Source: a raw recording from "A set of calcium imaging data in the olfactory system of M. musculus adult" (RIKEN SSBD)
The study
In vivo two-photon GCaMP imaging of the adult mouse olfactory system (sensory neuron cell bodies, their axon terminals in glomeruli, and mitral/tufted cells), comparing activity during nasal airflow and during odors at several dilutions.

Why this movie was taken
It is one trial of a concentration series that also includes other octylamine dilutions, 'Pna' (probably phenethylamine) and a blank. The mouse is tracheotomized, with artificial sniffing at one cycle per 0.6 s (inferred). GCaMP3 reports calcium in mitral/tufted cells, inferred to be dendrites in glomeruli. Odor name and dilution come from the file label 'Oca2700'. Both panels show the same 509 x 24 µm strip, 0.66 µm per pixel. Top: gray fluorescence, fixed contrast, lightly smoothed. Bottom: dF/F against the mean of 37-42 s, 4 µm blur: black no change, red +30%, yellow +80%, white +150% or more, blue -25%, cyan -50%. The 377 frames, 0.106 s apart (each the mean of 3 scans), cover 37.0-76.9 s of a 77 s recording. Stimulus times are unknown and no sniff trace is given. Detector offset is not subtracted; motion and bleaching are not corrected, so shifts or drift can mimic signal changes. The recording was not chosen for its content and may be uneventful.

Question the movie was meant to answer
Does fluorescence change along the strip during this trial and, if so, where, when, in which direction, and with any rhythm related to the sniff cycle?

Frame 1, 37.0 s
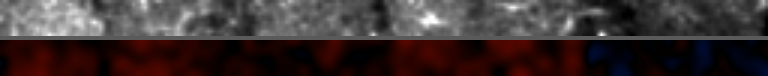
This strip, about half a millimetre long, probably crosses several glomeruli, where mitral and tufted cells spread their apical dendritic tufts to receive glutamate from sensory axons. Each glomerulus normally collects axons from neurons sharing one odorant receptor, so an odor should engage some glomeruli and spare others. Periglomerular and short-axon cells inhibit these tufts within and between glomeruli, so calcium can fall as well as rise. GCaMP3 reports that calcium, though slowly enough to blunt a 0.6 s sniff rhythm. Airflow alone can also drive the circuit, because sensory neurons fire to rhythmic air movement, thought to be at least partly a mechanical response (PMC7378796); the trial asks what octylamine adds to or subtracts from that drive.

The tufts are already resting at uneven brightness: grainy, bright neuropil patches, probably glomerular, are separated by darker gaps and a round dark profile that could be an unlabelled cell body or vessel. Calcium signal sits about 5% above the 37-42 s mean through most of the bright neuropil, and near or slightly below it in the dim stretch at one end. That broad, weak elevation could be one phase of a sniff-locked rise, spontaneous activity, or the tail of earlier activity; bleaching or a small tissue shift could also contribute. A single frame inside the reference window cannot show an odor response.

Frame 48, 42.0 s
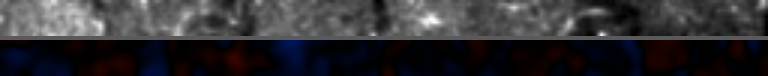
The mitral/tufted dendrites already follow a steady rhythm of about 0.60 s, the inferred sniff period, with no sustained response. Calcium in the brightest end patch swings by about 6-7% either side of its mean for eight cycles; the patch around the brightest spot and its neighbours swing by 3-4%, while the middle patch and the dim far patch barely move. The broad elevation at 37.0 s was one crest of this cycle, gone within 0.3 s, so neither bleaching nor a lingering earlier response explains it. Airflow striking the sensory neurons is the likely drive, since no lasting change accompanies it.

Neighbouring patches are slightly offset in time. At 41.1 s the end patch is already raised while the patch around the brightest spot is still low, and averaged over cycles the end patch leads by roughly 0.05 s. Glomeruli probably receive air-driven input of different strength and phase, shaped by local inhibition. Sideways tissue movement is too small to account for the swings, though slight axial movement could add to them. This whole interval also defines the dF/F reference.

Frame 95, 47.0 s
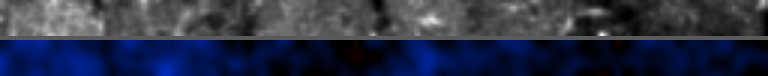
The mitral/tufted tufts keep beating at about 0.60 s around baseline, with no sustained response yet. The dips at 42.8 and 45.3 s and the recoveries at 43.7 and 46.1 s are phases of this cycle, strongest in the brightest end patch at about 6-7% either side of its mean. The dip at 47.0 s is the deepest here, about -8 to -10% in the two patches at the brighter end and around the brightest spot; only its persistence would separate a trough from the start of suppression.

The end patch's neighbour also does things the others do not. It rises to about +10% at 44.3 s and stays raised at 44.4 s while the brighter end patch is already falling, then misses the following beats, sinking to about -9% by 45.8 s while the end patch still crests at 45.4-45.5 s. That supports separate glomeruli, each with its own excitatory input, probably shaped by periglomerular inhibition, better than a uniform brightness change would. The shared beat fits a common drive such as airflow, though small axial movement could contribute.

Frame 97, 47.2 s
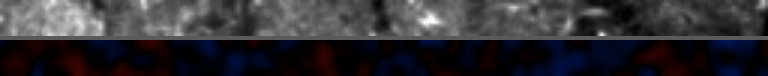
The widespread dip reverses within about 0.2 s, so the tufts were passing through a trough rather than entering lasting suppression. At 47.1 s calcium signal is already recovering in the two patches at the brighter end, while the patch around the brightest spot and the one beyond it stay low. By 47.2 s the brighter end sits at or slightly above baseline, and the rest is a weak mosaic, with the patch beyond the brightest spot still partly low.

Renewed sensory input, probably the next artificial inhalation, could refill dendritic calcium this quickly, and GCaMP3 generally follows rises faster than falls. The staggered recovery is less than a frame to a frame long, but it repeats the order of the earlier cycles, in which the end patch leads the patch around the brightest spot by about 0.05 s. That fits glomeruli driven at slightly different sniff phases. Borders and bright spots stay in place, arguing against a sideways shift; slight axial movement remains possible. This turn continues the 0.60 s beat and gives no sign of an odor response.

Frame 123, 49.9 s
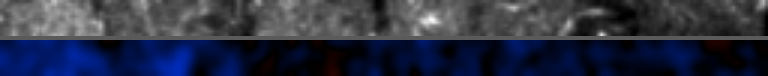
The tufts continue their 0.60 s beat, with clearer differences between patches but no sustained odor response. Calcium signal falls along the strip at 47.6 s. The end patch's neighbour then rises most, to about +9% at 47.8 s and +8% at 48.4 s, while the end patch crests at only +2 to +5%. Between these beats, at 48.1 s, the end patch drops to about -11% up to its border while its neighbour stays near baseline. The neighbour's crest is weaker at 49.0 s, and both are low again by 49.9 s. Such patch-bounded differences, in tissue whose borders hold still, fit glomeruli with their own input strength better than simple movement.

The end patch's cycle is also sinking slowly: its crests, near +10% at 43.0 s, reach only about +1% by 49.6 s, and its troughs deepen to -11%. Bleaching or slow adaptation could do this, because the blank trial of the same strip shows a similar drift. The regular beat itself is probably airflow-driven.

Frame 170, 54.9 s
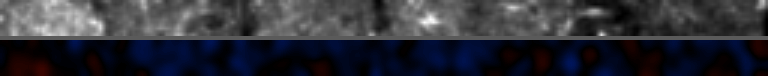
The mitral/tufted tufts keep their 0.60 s beat without a sustained odor response, while slower, patch-specific shifts ride on it. The end patch's neighbour sinks to about -7 to -11% from 50.0 to 51.2 s and loses most of its beats, although the end patch still crests at 50.1, 50.8 and 51.4 s. The relation then reverses: around 52.3-53.0 s the end patch swings between about -5 and -15%, while its neighbour recovers to near baseline. By 54.5-54.9 s the end patch crests at baseline again. Slow changes this independent, in tissue whose borders hold still, fit separate glomeruli with their own background input, probably shaped by local inhibition, better than bleaching or a shared tissue movement.

The beat stays regular throughout: the end patch swings by nearly 6% either side of its mean, the patch around the brightest spot by about 4%, and the dim far patch by only about 2%. Low moments such as 52.5 s in the end patch are therefore a lowered background under an intact rhythm, not a break in it.

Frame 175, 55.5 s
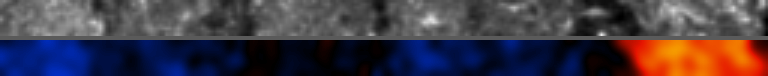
The mitral/tufted dendrites of one glomerulus, at the dim end beyond the dark profile, switch on abruptly: the first change here well beyond the background swings. Calcium signal there is only weakly raised until 55.4 s, then jumps to roughly +50% by 55.5 s. The rise fills the patch and stops at the dark gap, and previously faint dendritic strands brighten in place, so movement is a poor explanation.

An odor arriving probably made one receptor's sensory axons release glutamate together, driving calcium entry through NMDA receptors and voltage-gated channels across the shared tufts. Octylamine is very likely the cause: in the blank trial of this strip the same tufts make no such jump, and in the trial with octylamine at 1:300 they jump within about 0.3 s of this moment.

Meanwhile the brightest end patch falls below baseline from 55.3 s, and the patch around the brightest spot dips too. Inhibition between glomeruli could contribute, but this decline precedes the jump and coincides with a trough due on the 0.6 s beat; persistence would distinguish them.

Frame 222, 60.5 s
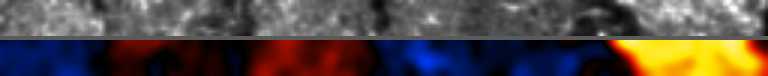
The glomerulus beyond the dark profile more than doubles its GCaMP3 fluorescence and then steadily relaxes while the odor input lasts. Its mitral/tufted tufts peak near +115% at 56.2 s and fall to about +75-80% by 60.5 s, with a ripple of about 7% either side on the 0.6 s beat. Each inhalation probably brings fresh octylamine, while receptor adaptation or inhibition of the axon terminals lowers the average.

The end patch now averages about -14%, below baseline at every moment, and its beat falls to half its earlier size. The blank trial shows only a small dip there at this time and keeps its beat, so octylamine probably weakens the air-driven input. Imaging of glutamate has found that suppressed mitral/tufted tufts nearly always receive less glutamate (PMC8059884), which would favour lost input over lateral inhibition. The patch around the brightest spot falls by about 6%, but the blank falls almost as far, so much of that dip probably comes with the switch in airflow.

The neighbour rises on each beat, most at 58.6 s (+11%), and the middle patch climbs gradually to crests of +12% by 60.5 s, a weak excitation absent from the blank.

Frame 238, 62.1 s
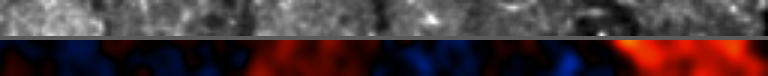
The glomerulus beyond the dark profile is now switching off: its mitral/tufted tufts still reach about +84% at 61.1 s, then fall in ripples to about +25% by 62.1 s, the strands fading in place. A fall of this size within a second, about six seconds after onset, probably means octylamine delivery has ended and glutamate release is dropping. GCaMP3's slow decay would stretch the fall.

The end patch dips to about -16% at 61.3 s but crests at -1 to -2% at 61.6 and 62.1 s, its beat larger again. Air-driven input probably returns as odor leaves. The patch around the brightest spot recovers only partly by 62.1 s; in the blank trial it also rises at this time, so its recovery partly reflects the end of the delivery itself rather than of octylamine.

The middle patch does not switch off with the odor: it still crests at +9 to +14%, its weak excitation outlasting the main response. The end patch and its neighbour swing together on the 0.6 s beat, lower at 60.8, 61.3 and 61.9 s and higher between.

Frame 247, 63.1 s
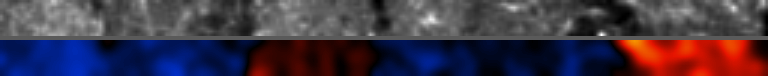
The responding glomerulus stops switching off and turns upward: its mitral/tufted tufts bottom out at about +18-20% near 62.3-62.4 s, then climb back to about +27% by 63.1 s. Simple indicator decay should have kept lowering the signal, so some drive persists or returns, perhaps from octylamine clearing slowly from the nasal lining, or from sustained depolarization of the tufts. Sensory glutamate release onto mitral/tufted tufts can outlast an odor in some glomeruli (PMC8059884).

The end patch keeps beating: it falls at 62.5-62.7 s, rebounds to about -4% at 62.8 s, then drops to -13% at 63.1 s, so its near-recovery at 62.1 s was one crest of the cycle. Its neighbour follows with smaller swings and also ends low, near -9%. The middle patch crests at about +14% at 62.3 and again at 62.9 s, one 0.6 s cycle apart, and weakens between, so air-driven input rides on its weak excitation. Unequal sensory drive or local inhibition across fixed borders fits these differences better than movement alone.

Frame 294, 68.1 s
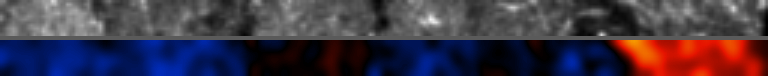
The responding glomerulus holds a second, much lower plateau, and it now beats against the others. Its mitral/tufted tufts average about +28% from 63.1 to 68.1 s, slightly easing at 66.4 s, with small swings that crest when the end patch is in its trough, nearly half a cycle out of step. In the blank trial the same tufts beat in step with the rest, so each puff of air now seems to lower their calcium. Airflow-driven inhibition from neighbouring glomeruli, or air briefly diluting lingering octylamine, could do this over a steady drive from retained odor or depolarized tufts.

The end patch swings between about -3 and -16%, a level the blank also reaches, so its suppression has largely lifted and the remaining offset is probably slow drift. Its neighbour stays below baseline throughout, but the blank drifts down there too, which weakens a case for lasting inhibition. The middle patch's weak excitation fades from about +9% to +4-5%, still beating, its crests lagging the end patch by about 0.07 s. The pattern repeats every 0.6 s, not merely every 2.4 s.

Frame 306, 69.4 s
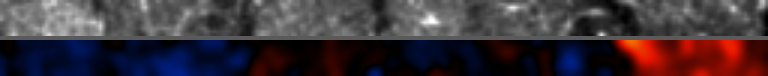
The tufts keep swinging with the 0.6 s beat, so their airflow-driven input is intact. Calcium in the end patch is low at 68.5 and 69.2 s, but nearly reaches baseline at 68.9 s and recovers again by 69.4 s. The middle patch rises at 68.3 and 68.9 s, fades between and afterward, then rises weakly at 69.4 s. The tufts around and beyond the brightest spot follow the same sequence. Sniff-timed input riding on different offsets, lower in the end patch and slightly raised in the middle one, could produce this; sniff-linked axial movement could add to it. The end patch's neighbour remains below baseline throughout, with shallower swings.

The responding glomerulus runs opposite to them: it sits near +26% at 68.5 and 69.1 s, when the end patch is low, eases to about +23% at 68.8-68.9 s, and drops to +17-19% at 69.3-69.4 s as the others recover. Its drive is therefore not simply smoothed by GCaMP3; each puff of air seems to subtract from it, through inhibition or through dilution of lingering octylamine.

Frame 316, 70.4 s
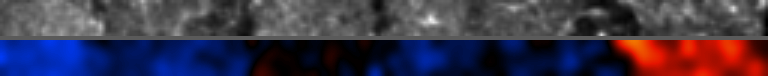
The tufts go through two more cycles of the 0.6 s beat, slightly out of step in the same way each time. The middle patch crests near 70.1 s and is back near baseline by 69.8-69.9 and 70.4 s. The end patch leads it: it is already down to -13% at 69.6 s and -11% at 70.2 s while the middle patch is still raised, then reaches its deepest level here, about -18%, at 70.4 s. This lead of about 0.07 s was present before 55 s and also occurs in the blank trial, so it reflects a standing difference between glomeruli, such as sensory input arriving earlier, rather than an effect of octylamine. Its neighbour stays low, coming closest to baseline at 70.1 s.

Tufts around the brightest spot dip at 69.7-69.9 and 70.4 s, and the spot itself dims then, so sniff-linked axial movement may contribute. The responding glomerulus continues its opposite beat, near +26% at 69.7 s, down to +17% at 70.1-70.2 s and back to +25% by 70.4 s, as if airflow briefly held it down.

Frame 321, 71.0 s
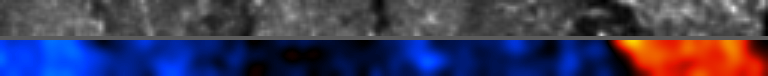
The beating glomeruli miss a beat and sink: the rebound due near 70.6-70.7 s does not come. Calcium in the end patch's tufts keeps falling from about -18% at 70.4 s to -27% by 71.0 s. Its neighbour falls to -14%, the tufts around the brightest spot to -16%, and the middle patch from baseline to about -5%. The same collapse begins at the same moment in the blank trial, so it does not need odor; artificial airflow probably stops here. Losing the next round of sensory input would let calcium and the slow GCaMP3 signal run down together, which means sniffing had been holding these tufts up.

The responding glomerulus does the opposite, climbing from about +25 to +39%, roughly twice its low point of +17% just before. In the blank its tufts fall with the rest, and with octylamine at 1:300 they rise, so neither dimming nor a tissue shift explains the change. Its drive after octylamine does not need each sniff; release from airflow-driven inhibition, or octylamine no longer carried away by air, could explain the rise.

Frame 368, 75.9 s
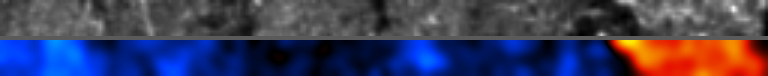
The tufts that had been beating settle into a steady low state, and the rhythm is gone. From 71.0 to 75.9 s calcium in the end patch stays near -27 to -30%, its neighbour near -14% and the tufts around the brightest spot near -17%, while the middle patch sits slightly below baseline. No 0.6 s beat remains in any of them. A lasting halt in airflow explains this best, and the blank trial settles to almost the same levels. The reference period included air-driven calcium, so "below baseline" here mostly means lost excitation rather than odor-linked inhibition; in awake mice too, airflow-evoked sensory firing helps set the resting activity of glomeruli (PMC13116878).

The responding glomerulus rises a little further, to about +45%, and stays at +40% or more without any beat, so this late activity needs no fresh odor with each sniff. In the blank its tufts fall instead, which makes a lasting axial shift a poor explanation. Octylamine retained in the nasal lining or prolonged tuft depolarization could sustain it. Nothing here records airflow or odor directly.

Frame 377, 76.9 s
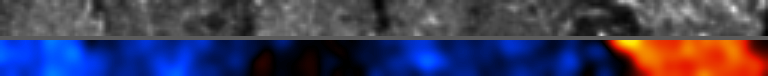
The circuit ends the recording without visible change, holding the state it entered near 71 s. This last second spans more than one 0.6 s cycle, yet calcium in the tufts that once beat shows no trough or rebound: the end patch stays near -28%, and its neighbour and the tufts around the brightest spot stay near -15 and -16%. The middle patch only flickers around baseline, most near 76.2-76.3 s, without a repeating crest. Sniff-timed drive has evidently stopped, probably because airflow has.

The responding glomerulus still holds about +42%, some 21 s after it switched on and without sniff-like modulation. Retained octylamine or prolonged tuft depolarization remains possible, and the two cannot be separated here. A lasting axial shift is now a weak alternative, because at the end of the blank trial the same tufts sit about 18% below their own baseline while the rest of the strip looks much the same.

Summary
Mitral and tufted cells spread dendritic tufts inside glomeruli, where receptor-specific sensory axons excite them and local interneurons restrain them; GCaMP3 reports the resulting calcium. From the first second the tufts beat every 0.60 s, by up to 6-7% either side of the mean, with small fixed timing differences between patches, as expected if artificial airflow drives sensory neurons. At 55.4-55.5 s one glomerulus beyond the dark profile switched on, peaked near +115% at 56.2 s, relaxed to about +80% by 61 s, then fell to +18-20% at 62.3 s. It recovered to a plateau near +25-30%, beating opposite to the others. The brightest end patch meanwhile fell by about 8% and its beat halved, while the middle patch was weakly excited to crests of +12-14%, fading slowly. At about 70.4 s the beat stopped: the other patches sank to steady low levels, whereas the responding glomerulus rose again to about +42-45% and stayed there. Octylamine is very likely the cause of the main response, and a halt in airflow the likely cause of the late change.

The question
Answered for where, when, direction and rhythm, though causes are inferred. Fluorescence rises strongly only in the glomerulus beyond the dark profile (frames at 55.4-56.2 s; fall at 61.1-62.3 s; second rise at 70.4-71.5 s). The blank trial lacks this rise and octylamine at 1:300 reproduces it. Decreases need care: the end patch's dip at 55.5-61 s exceeds the blank's, but the dip around the brightest spot is nearly as large in the blank, and the deep fall after 70.4 s is the same there, so that fall is not an odor effect. A 0.60 s rhythm is present in most patches from 37 to 70.4 s and absent at 71-76.9 s; in all five trials examined it ends at the same time. It matches the inferred sniff period, but no sniff trace confirms it. Sideways movement is too small to explain it; axial movement could add to it. The percentages include detector offset, so true changes are larger.

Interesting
1. The responding glomerulus stayed active after the odor response fell, dipped with each beat, and rose when the beat stopped. The late rise also occurs with octylamine at 1:300, but the same tufts fall in the blank and in both 'Pna' trials examined. Airflow may inhibit these tufts through neighbouring glomeruli, or carry lingering octylamine away. I am confident of the rise and its dependence on octylamine, not of the mechanism. Test by stopping airflow at different delays after octylamine, imaging sensory axons at the same time, and blocking GABA receptors locally.

2. The other patches sank together when the beat stopped, with or without odor. Airflow seems to sustain much of their resting calcium, so a low signal can mean lost excitation. High confidence in the fall, moderate in airflow as its cause. Test by stopping and restarting airflow without odor while recording flow.

3. During the odor the end patch's beat halved, and with octylamine at 1:300 the beat around the brightest spot vanished. Octylamine may block air-driven sensory input, as reduced glutamate release in suppressed tufts would suggest (PMC8059884). Moderate confidence. Test by imaging sensory axon terminals or a glutamate sensor in the same glomeruli across dilutions.

